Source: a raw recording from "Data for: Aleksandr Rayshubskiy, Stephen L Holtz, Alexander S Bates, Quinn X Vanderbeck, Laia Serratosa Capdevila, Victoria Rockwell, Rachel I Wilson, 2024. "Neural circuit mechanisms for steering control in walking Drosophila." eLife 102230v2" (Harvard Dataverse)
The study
The paper concerns neural circuits for steering in walking Drosophila. This part of the deposit holds 177 volumetric two-photon trials of the central complex, from four experimental and four control flies. Folder and file names suggest that pump puffs (presumably ATP) were meant to activate P-EN1 neurons through the ATP-gated channel P2X2 while E-PG compass neurons were imaged; controls lack the P-EN1 driver.

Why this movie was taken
It is one trial of that collection, experimental fly 19, trial 3, not selected for its content. Inferred genotype: GCaMP6f in E-PG neurons (60D05), P2X2 in P-EN1. Top: green, inferred GCaMP6f (brighter when calcium rises); magenta, red detector, source unknown. Bottom: green dF/F of the same field, black-red-yellow-white for 0 to 2.9; baseline is each pixel's 20th percentile. 250 frames, 0.242 s each, 0 to 60.5 s. Inferred puffs at 7.7, 19.0, 32.1, 48.3 and 58.8 s, from an unlabelled rig channel; substance, dose and site unrecorded. Each frame averages 3 volumes of 16 planes, so depths overlap. Smoothed, no motion correction: brain movement can change dF/F. Neuropil unnamed (possibly ellipsoid body), orientation and scale unknown, walking not shown.

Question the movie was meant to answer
Does the green signal change in strength or position over the trial, and does any change relate to the puff times?

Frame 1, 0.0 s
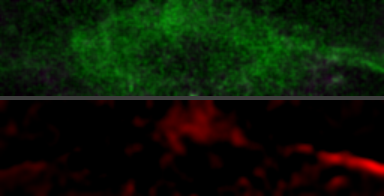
E-PG neurons, the presumed source of the GCaMP6f signal, are the fly's heading compass. Other work shows their dendrites tiling the ellipsoid body, each wedge standing for one direction, with mutual excitation and broad inhibition holding activity to a single calcium bump. E-PGs excite P-EN1 neurons in the protocerebral bridge, and P-EN1s project back to the ellipsoid body offset by about one wedge, so when a turn drives one side harder, the bump rotates. If the inferred design is right, puffed ATP will open P2X2 channels in P-EN1s and depolarize them without a real turn, testing whether they can push the compass to a new position.

No puff has been delivered yet, so this is the circuit's own activity. The labelled arbors form a broad arch around a dimmer centre, plausibly ellipsoid body, and calcium is modestly above baseline at the crown while both flanks stay near baseline. That single local rise fits a weak bump, though one frame cannot establish it. The strongest relative rise lies in a thin process beyond one flank. It may be an active neurite bundle, but so narrow a structure could also brighten in dF/F through slight brain movement.

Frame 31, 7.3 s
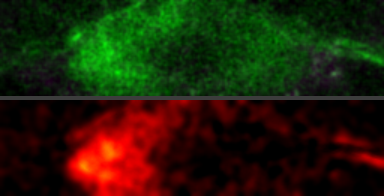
The E-PG compass is already moving before any puff, so this travel belongs to the circuit itself. The tentative crown bump now looks real: calcium there strengthens by 1.2 s, spreads down the flank opposite the thin process by 2.4 s, and concentrates at that flank's lower end by 2.9 s with the crown at baseline. It then weakens and, after a faint trace across at 3.9 s, becomes strongest low on the process side from 4.9 s, peaking there at 5.6 s while the first flank nearly empties. It is faint and split at 6.1 s, then returns to the first flank, about as strong by 7.3 s as at 2.9 s.

Such stepwise travel fits neighbouring wedges being recruited while others are silenced, probably by P-EN1 drive during turning, though walking is not shown. The weak, divided phases could be a bump in transition, or rapid motion blurred by averaging. The thin process alternates between one strand and two, favouring brain movement there. With the puff 0.4 s away, a later shift or rise alone will not prove an ATP effect.

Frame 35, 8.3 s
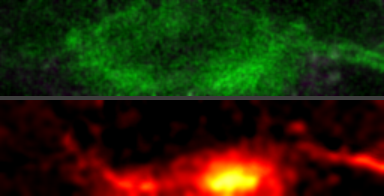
The E-PG compass abruptly changes its active site just after the inferred puff at 7.7 s. Before it, calcium on the flank opposite the thin process had begun extending back toward the crown, and it held there at 7.8 s. By 8.0 s, about 0.3 s after the puff, that flank dims while calcium rises along the lower rim and most strongly low on the process side. By 8.3 s this focus is the strongest activity so far, and the crown is at baseline.

The rim between the two sites lights up in the same frame as the new peak, so the bump may have swept round quickly or been ignited in place; averaging over a quarter of a second cannot separate the two. Either way the sequence is what P2X2 activation of P-EN1s might produce: in other work, activating P-ENs excites E-PG neurons (PMC5440168), and broad inhibition probably extinguishes the old bump. Activity also reached this side unprompted at 4.9 to 5.8 s, at about half this strength, so one coincidence is suggestive only. Tissue movement may alter local dF/F, but would not readily explain two opposite, large changes.

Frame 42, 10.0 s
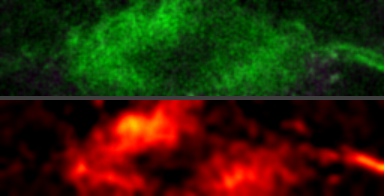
The E-PG compass holds its new position for about a second, then activity begins returning toward its pre-puff side. Calcium low on the process side peaks at 8.5 to 8.7 s while the old focus and the weaker lower-rim band fade, so one bump dominates, as broad inhibition would enforce. This bump stays in roughly the same place but weakens by 9.5 s. The crown shoulder and opposite flank then rise at 9.7 s and overtake it by 10.0 s, with no bright peak seen crossing between them.

This handoff looks more like a jump than a slide. The two-site phase may be a real transition, stretched by GCaMP6f's slow decay and volume averaging. As ATP drive wanes, sensory input or a corrective turn could restore the earlier heading, but a spontaneous shift would look similar. The displacement is therefore transient, consistent with a puff effect but not proof of one.

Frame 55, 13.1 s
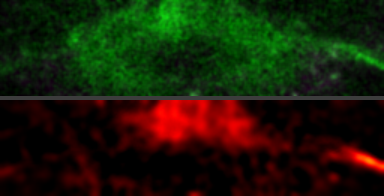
The E-PG compass completes its return to one bump, then carries it back over the crown with no puff in this interval. By 10.4 s calcium low on the process side has fallen to near baseline while the opposite flank strengthens, as expected if broad inhibition lets one site win. The winning bump shifts toward the crown at 10.9 s and back down the flank at 11.7 s, its strongest point here. It then centres on the crown by 12.1 s and spreads toward the process-side shoulder by 13.1 s as the old flank empties.

This last movement passes through adjoining regions, so it looks like a slide, unlike the handoff across the ring at about 10 s. Ordinary P-EN1 turning signals probably drive it, though walking is not shown. The bump ends broad and weak, perhaps from reduced circuit drive or rapid travel blurred by averaging. A sharply cut upper flank edge at 12.6 s suggests some brain movement, which would not easily produce the whole sequence.

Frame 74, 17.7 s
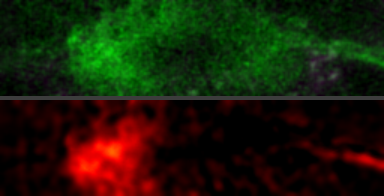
The E-PG compass keeps a single bump near the crown for about four seconds, then swings it to the flank opposite the thin process, all before the 19.0 s puff. Calcium briefly reaches down the process-side flank at 13.8 s. By 14.6 s it has strengthened over the crown and the opposite shoulder, and by 15.6 s it has re-centred on the crown. There it falls to about half in place at 16.3 s, slips toward the opposite shoulder at 16.5 s, and is back on the crown at 17.0 s, so the bump's strength can vary separately from its position. In other work bump amplitude rises with turning speed (PMC5440168), so a pause in turning may explain the dip. The tissue hardly shifts sideways at this time, although movement in depth or activity beyond the crown's cropped edge remains possible.

By 17.7 s the opposite flank holds the bump and the crown is near baseline. Shifting to this adjoining region within 0.7 s probably reflects fast turning drive through P-EN1s. Since the circuit can move this quickly unprompted, speed alone cannot mark the earlier post-puff shift as ATP-driven. The bump's present flank is the starting point for judging the next puff.

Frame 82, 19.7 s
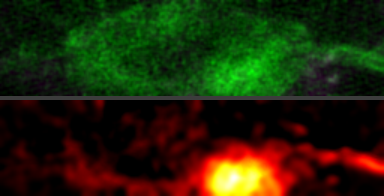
The E-PG compass again moves its activity low on the process side after a puff, the same region as after the first. Beforehand, the bump holds on the opposite flank to 18.0 s, shifts to that flank's lower end by 18.5 s, then weakens and is split between there and the crown shoulder by 19.0 s. At 19.2 s it flares along that whole flank and shoulder. By 19.4 s calcium rises strongly at the new focus while the older sites linger faintly and the rim between stays weak. By 19.7 s the new focus is about as strong as the first post-puff peak and the old sites are near baseline.

The repeat strengthens the case for an ATP effect. In other work, activating P-ENs excites E-PG neurons (PMC5440168). Here, driven P-EN1s probably ignite one E-PG set, and inhibition silences the rest. The silent gap between the two sites makes this look more like ignition at a distance than the first puff did. However, the bump was already unstable, with a weak lower-rim trace at 18.5 s and some brain movement, so a spontaneous shift may have contributed, and controls are still needed.

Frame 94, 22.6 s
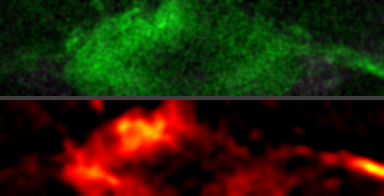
The E-PG compass holds its post-puff position for about two seconds, then lets go and rebuilds activity on its pre-puff side. Calcium low on the process side peaks at 20.2 s, reaching the top of the dF/F scale, and stays strong through 21.1 s, spreading slightly up that flank while the rest of the ring remains weak. This stronger, longer hold than after the first puff could reflect more ATP drive to P-EN1s, though dose is unrecorded.

By 21.6 s the bump has dropped sharply, faster than it weakened earlier, suggesting that E-PG firing fell abruptly. Weak activity then occupies both sides until 22.1 s, as if neither yet suppresses the other. By 22.6 s the crown shoulder and opposite flank dominate, with only a faint remnant at the puff-associated site. No bright peak is seen crossing between them, so this again resembles a jump. Returning twice to that side probably means that sensory or self-motion input restores the earlier heading once drive wanes, but the fly may simply have turned.

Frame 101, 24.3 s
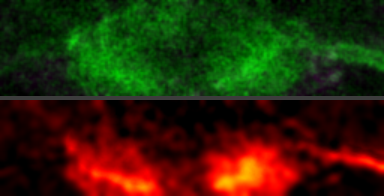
The E-PG compass strengthens its restored bump, rotates it down the flank opposite the thin process, then begins handing activity to the process side, over four seconds after the last puff. Calcium moves from the crown shoulder into that flank between 22.8 and 23.3 s while the process side falls to near baseline. The bump is broadest and brightest at 23.8 s and shifts to the flank's lower end at 24.1 s. By 24.3 s it has dropped sharply, and the low process-side region, faintly active since 23.6 s, is now strongest.

Both lower ends are active, so the bump is probably crossing along the lower rim, partly outside the field; earlier apparent "jumps" could be similar fast rotations. At 23.8 s the bump is as wide as the one after the second puff, but less intense, with a regional mean dF/F near 1.9 against 2.7. Turning input through P-EN1s probably suffices for a bump of this size, so a large bump alone does not mark an ATP effect.

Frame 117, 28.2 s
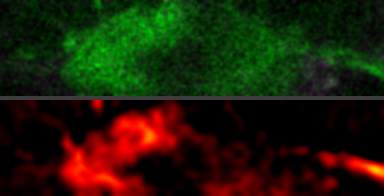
The E-PG compass finishes handing its bump to the process side, lets it fade, then rebuilds it on the opposite flank and sweeps up toward the crown, with no puff since 19.0 s. By 25.0 s only the low process side is clearly active. From 25.2 to 27.0 s calcium is weak and wavers between both lower ends, with a brief recovery on the process side alone at 26.5 s, so the bump probably lingers near the lower rim, partly outside the field. Less walking could also lower E-PG drive, but walking is not shown.

Activity regains the opposite flank's lower end at 27.5 s and extends to the crown shoulder by 28.2 s. This order fits rotation through adjoining wedges; the two foci at 28.2 s may reflect fast travel smeared by averaging and slow GCaMP decay. The thin process brightens as it again becomes one strand and the whole brain shifts, so movement may sharpen some edges.

This unprompted visit and return follows the same path between sites as both post-puff sequences, so position alone does not identify an ATP effect. The visit is weaker, though: it reached about 1.3 in mean dF/F, against 2.1 and 2.7 after the puffs.

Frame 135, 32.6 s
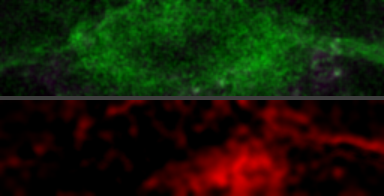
The E-PG compass loses its bump on the flank opposite the thin process and, for the third time after a puff, becomes active low on the process side. First the two foci of 28.2 s merge into one broad bump by 29.6 s, as mutual excitation would favour. Calcium then peaks at that flank's lower end at 30.4 s and moves up toward the crown shoulder by 31.1 s, probably under P-EN1 turning drive. The whole brain also shifts abruptly between these times, but the move remains when that shift is allowed for.

By 31.8 s the bump has collapsed, though the tissue sits much as it did at 31.1 s, so a real fall in E-PG firing is likelier than brain movement. A weak remnant re-centres on the crown until 32.1 s. The collapse precedes the 32.1 s puff, so ATP cannot have caused it. By 32.6 s weak activity fills the low process side and adjoining lower rim while the crown and old flank are at baseline.

Reaching one region after all three puffs favours an ATP effect, with driven P-EN1s perhaps capturing a weakened compass. Yet the early collapse and unprompted visits there leave spontaneous rotation possible.

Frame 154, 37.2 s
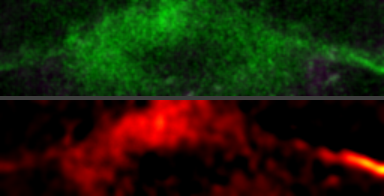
The E-PG compass turns its weak post-puff activity into one intense bump, then carries it over the crown to the opposite flank. Calcium low on the process side reaches the top of the dF/F scale by 33.3 s, 1.2 s after the puff, while the rest of the ring falls silent. Such growth is what P-EN1 drive amplified by mutual excitation and sharpened by inhibition would give. A hooked neurite appearing beside it suggests brain movement, but the broad rise in raw GCaMP signal is too large to be explained easily that way.

By 34.0 s the bump extends up that flank. It weakens and reaches the process-side shoulder and crown at 35.0 s, fades at 35.7 s, recovers at 36.4 s and spreads over the crown to the opposite flank by 37.2 s. This return passes through neighbouring wedges, probably under turning input, so the jump-like returns after the first two puffs are not a general rule. The repeated post-puff site still favours ATP, though the early collapse leaves spontaneous rotation possible.

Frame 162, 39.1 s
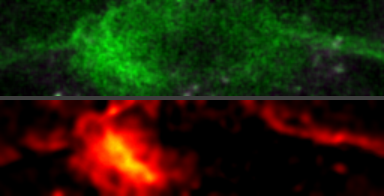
The E-PG compass first concentrates its broad bump, then rotates it down the flank opposite the thin process, about seven seconds after the last puff. By 37.4 s calcium has strengthened on that side's crown shoulder while the process-side shoulder falls toward baseline, as mutual excitation and broad inhibition would produce. The bump holds there until 38.1 s, then dims slightly as it edges downward at 38.4 s. By 38.9 s it is intense on the flank, and by 39.1 s it stretches to the flank's lower end with the crown nearly silent.

This burst of movement and strength probably reflects a turn, since bump amplitude rises with movement in other work. Shifting neurites show that the brain moved too, but the broad rise in raw GCaMP signal argues for real activity.

Since 33.3 s the bump has swept most of the visible ring in one direction. Continuing along the lower rim would return it to the process side without ATP, as around 24 s.

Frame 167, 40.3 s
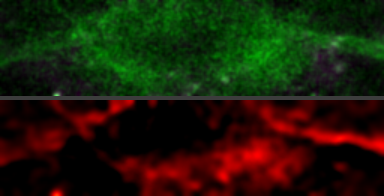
The E-PG compass carries its bump off the flank opposite the thin process and along the lower rim to the low process side, eight seconds after the last puff. Calcium leaves the upper flank by 39.4 s, gathers into a compact focus at its lower end, and stays there through 39.8 s. It then falls sharply by 40.1 s as activity spreads along the rim, and by 40.3 s the process side is strongest, joined to the old site by a weak continuous band.

This nearly completes a circuit of the ring since 33.3 s, probably one sustained turn integrated through P-EN1s, with a brief pause. The dimming during the crossing may reflect fast travel blurred by averaging, residual GCaMP signal, or a bump partly outside the field.

The band shows a rim route into the puff-associated region without a new puff, so arrival there is not specific to ATP. Activity is still much weaker than the post-puff peaks at 20.2 and 33.3 s.

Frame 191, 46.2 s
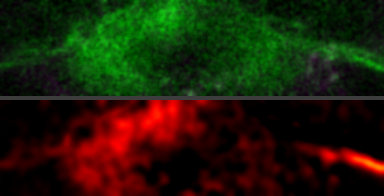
The E-PG compass builds a moderate bump on the process side with no new puff, then abandons it and re-forms activity on the opposite flank. By 41.3 s, about nine seconds after the last puff, calcium is centred on the lower to middle process-side flank and the rest of the ring is nearly silent. Mutual excitation and broad inhibition can therefore form a single bump here unaided. It reaches only about half the strength of the bumps after the first three puffs and is brief, so the site alone does not identify an ATP effect, but strength at this site may help.

By 42.3 s that site is near baseline and the opposite flank's lower end is weakly active, with a faint rim trace between them. A quick reversal along the rim is likely, though the route is unresolved. Activity is weak and shared between sides through 44.2 s, perhaps with less walking drive, before the opposite flank recovers at 45.0 s and broadens to the crown by 46.2 s. Brain movement probably sharpens the thin process then, but does not readily explain the broad ring changes. This bump is the approximate starting point for the 48.3 s puff.

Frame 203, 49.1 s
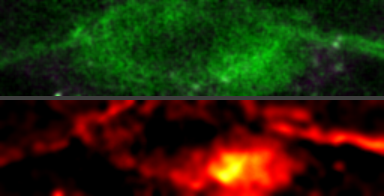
The E-PG compass becomes active low on the process side for the fourth time in four puffs, this time from the crown and opposite shoulder. Beforehand, its bump concentrates over the crown at 46.7 s and saturates part of the dF/F scale by 47.1 s, the strongest activity so far away from the process side and without a new puff. It fades by 48.1 s, before the 48.3 s puff, and at 48.6 s remains weakly on the crown shoulder and upper opposite flank while the process side is silent. By 49.1 s calcium there is intense, with a weaker lower-rim band, and the old site is near baseline.

The bump relocates far across the ring within half a second, with no bright peak seen crossing; the band leaves a fast rim route possible. The tissue barely moves across the puff, so brain movement cannot explain it. Such convergence from different starting states is what a fixed set of driven P-EN1s would impose, with inhibition silencing other wedges. Spontaneous visits keep this short of proof, but four matching arrivals within about a second of each puff make coincidence less likely.

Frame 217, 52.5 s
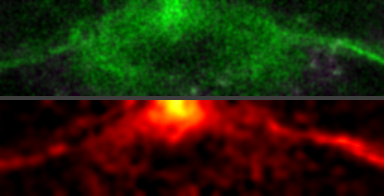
The E-PG compass holds its post-puff bump for about two seconds, loses it briefly to the opposite flank, regains it, then rebuilds activity over the crown. Calcium low on the process side saturates the dF/F scale at 49.6 s, 1.3 s after the puff, and remains strong but narrower at 50.3 s as a weak lower-rim band appears. By 50.8 s the opposite flank's lower half dominates, yet by 51.3 s the process side is intense again. The rim band fits a rapid swing there and back, though no bright peak is caught crossing.

That reversal could reflect competition between lingering P-EN1 drive and sensory or turning input, or simply two quick turns. Brain movement would not readily swap two broad, bright regions.

At 52.0 s weak activity is shared by the process-side flank and crown, and by 52.5 s the crown wins, as inhibition would favour. This is near the bump's position about a second before the puff, so the displacement again looks transient, but the excursion makes a simple restoration of heading less certain.

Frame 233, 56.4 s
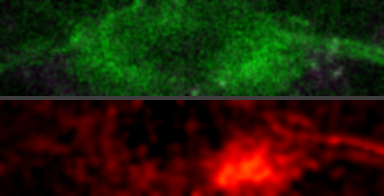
The E-PG compass rotates its bump from the crown down the flank opposite the thin process, lets it fade, then re-forms it low on the process side, with no puff since 48.3 s. Calcium spreads from the crown onto that flank by 53.2 s, occupies it more strongly by 53.7 s and concentrates at its lower end by 54.4 s. This orderly passage fits recruitment of neighbouring wedges, probably by P-EN1 turning drive.

By 55.2 s activity has weakened and spread back up the flank, and by 55.6 s it is faint there. The tissue barely moves between these times, so E-PG firing probably fell, perhaps with less walking, although the spread means position changed a little too. At 55.9 to 56.1 s both lower ends and the rim are weakly active, and by 56.4 s the process side dominates. A crossing along the lower rim is therefore likely, continuing the same rotation.

Such an unprompted arrival, about eight seconds after a puff as around 40 s, again shows that the site is not specific to ATP, though it is less than half as strong as after a puff. If the bump stays there, the 58.8 s puff can test little about relocation.

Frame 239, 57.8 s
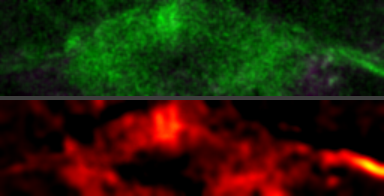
The E-PG compass becomes highly unstable, moving its bump through three sites in 1.4 s without a new puff. Calcium low on the process side falls sharply by 56.6 s, when both flanks are weakly active. The opposite flank's lower end wins by 56.9 s and holds through 57.1 s. Activity then returns to the process side, weak at 57.3 s and moderate by 57.6 s, less than half a post-puff peak, before a compact focus becomes strongest at the crown at 57.8 s while both lower flanks remain weakly active.

Rapid turning drive through P-EN1s could swing the bump along the lower rim and back, but competing E-PG sites could also trade dominance without crossing between them. The brain shifts at 57.6 s, when the thin process merges and brightens, so the weaker rise around the ring may be partly movement. The crown focus also brightens in raw GCaMP signal, favouring real activity.

Since the bump has left the process side, the 58.8 s puff may test relocation after all, though this volatility makes spontaneous arrival easy.

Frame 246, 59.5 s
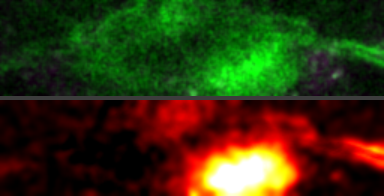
The E-PG compass settles into one strong crown bump, then jumps low to the process side for the fifth time in five puffs. Calcium at the crown grows from 58.1 s and nearly saturates the dF/F scale by 59.0 s, while the process side falls silent, so the volatility I noted at 57.8 s has ended. At 59.3 s, half a second after the 58.8 s puff, a separate focus appears there as the crown dims. By 59.5 s it is broadly saturated and the crown only faint.

Each site changes in place, with no peak between them, as expected if driven P-EN1s ignite one E-PG set and inhibition silences the other. This is the clearest case yet: the displaced bump was strong and stable, so a weakened compass is not required. The thin process splits, indicating brain movement, but raw GCaMP signal swaps sites too. Timing now strongly favours a puff effect, though ATP specificity still needs the controls.

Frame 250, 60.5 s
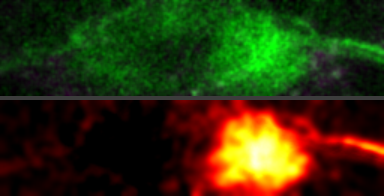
The E-PG compass holds its post-puff bump for about half a second, then begins sliding it up the process-side flank as the trial ends. Calcium low on that side stays saturated through 60.0 s, 1.2 s after the puff, while the last crown activity vanishes by 59.8 s, as broad inhibition would enforce. By 60.3 s the peak is weakening and shifting upward, and by 60.5 s it is centred on the mid-flank, reaching toward the shoulder. This passage through adjoining wedges resembles the move after the third puff and probably reflects turning input as P-EN1 drive wanes. A hooked neurite brightens nearby, so the brain moved too, but the raw GCaMP peak also shifts.

Overall, E-PG activity changes in both strength and position, and all five puffs are followed within about a second by a bump low on the process side, at a mean dF/F of 2.1 to 2.7. The same region was also visited unprompted, but those visits reached only 0.8 to 1.3. Site, timing and strength together make a puff effect very likely; this trial alone does not show that P-EN1 neurons carry it, and return after this puff is not captured.

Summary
E-PG neurons hold the fly's heading as one calcium bump. In other work, recurrent excitation sustains it, inhibition keeps it single, and P-EN1 neurons rotate it (PMC5440168). In this presumed ellipsoid body, GCaMP6f signal was weak at the crown at 0.0 s, then moved around the visible ring before any puff. Adjoining regions often activated in order, as from 33.3 to 40.3 s, when the bump almost circled the ring, probably under turning drive, though walking is not shown. After puffs at 7.7, 19.0, 32.1, 48.3 and 58.8 s, activity rose low on the process side within 0.3 to 0.6 s and peaked at about 1 s, while other sites fell toward baseline. It left within about three seconds of the first three puffs, and by four seconds after the fourth, following a brief excursion and return; by 60.5 s it was sliding up the flank. Unprompted visits, less than about half as strong as most post-puff peaks, occurred near 5.6, 24 to 25, 41.3, 56.4 and 57.6 s.

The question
The movie largely answers this. Green signal clearly changes in strength and position, and both are related to the puffs. All five puffs precede arrival in one region (8.3, 19.7, 32.6, 49.1 and 59.5 s) from different starting sites. Mean dF/F there peaks at 2.1 to 2.7, against 0.8 to 1.3 on unprompted visits; randomly placed puff times do not reproduce this. Strength elsewhere is a poorer guide, since the crown bump partly saturated without a new puff at 47.1 s. The strong crown bump at 59.0 s makes the last shift clearest. The brain moved during the trial, but not consistently with the puffs, and hardly at all after the third and fourth; allowing for movement leaves the pattern intact. In two trials from another experimental fly all nine puffs were followed by a bump at one site within a second, whereas in two driverless control trials (16 puffs, two flies) no puff-locked site was found, although one control had little signal. This supports dependence on the P-EN1 driver. Puff times, dose and site are inferred or unrecorded, and walking is unseen, so direct P-EN1 drive versus a puff-evoked turn is not settled.

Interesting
First, activity seemed to jump after the second and last puffs, with a dim gap between old and new sites, but after the first puff the lower rim lit up too, and elsewhere the bump slid. In work on E-PG stimulation, a distant local drive makes the bump appear at the new site and stay there (PMC9286743); here it left within seconds. Perhaps P-EN1 drive ends and turning or sensory input takes over. Confidence is low to moderate, because a rim route lies partly outside the field. Faster imaging of the whole ring, with puff position varied, would test this.

Second, the bump fell to about half nearly in place at 16.3 s, and collapsed by 31.8 s before a puff, both with little lateral brain movement. Bump gain may vary separately from heading, perhaps with walking. I am moderately sure of the fading, unsure of its cause. Recording walking and a calcium-insensitive reference marker would help.

Third, post-puff peaks differ from each other (2.1, 2.7, 2.2, 2.1, 2.7) with no steady trend, although all reach one region. Dose, or the state of the compass when the puff arrives, could set the size: the largest two followed an unsettled bump and a strong one, so neither state explains it simply. Confidence is low with five puffs. Recording puff volume and repeating puffs at matched bump positions would separate these.

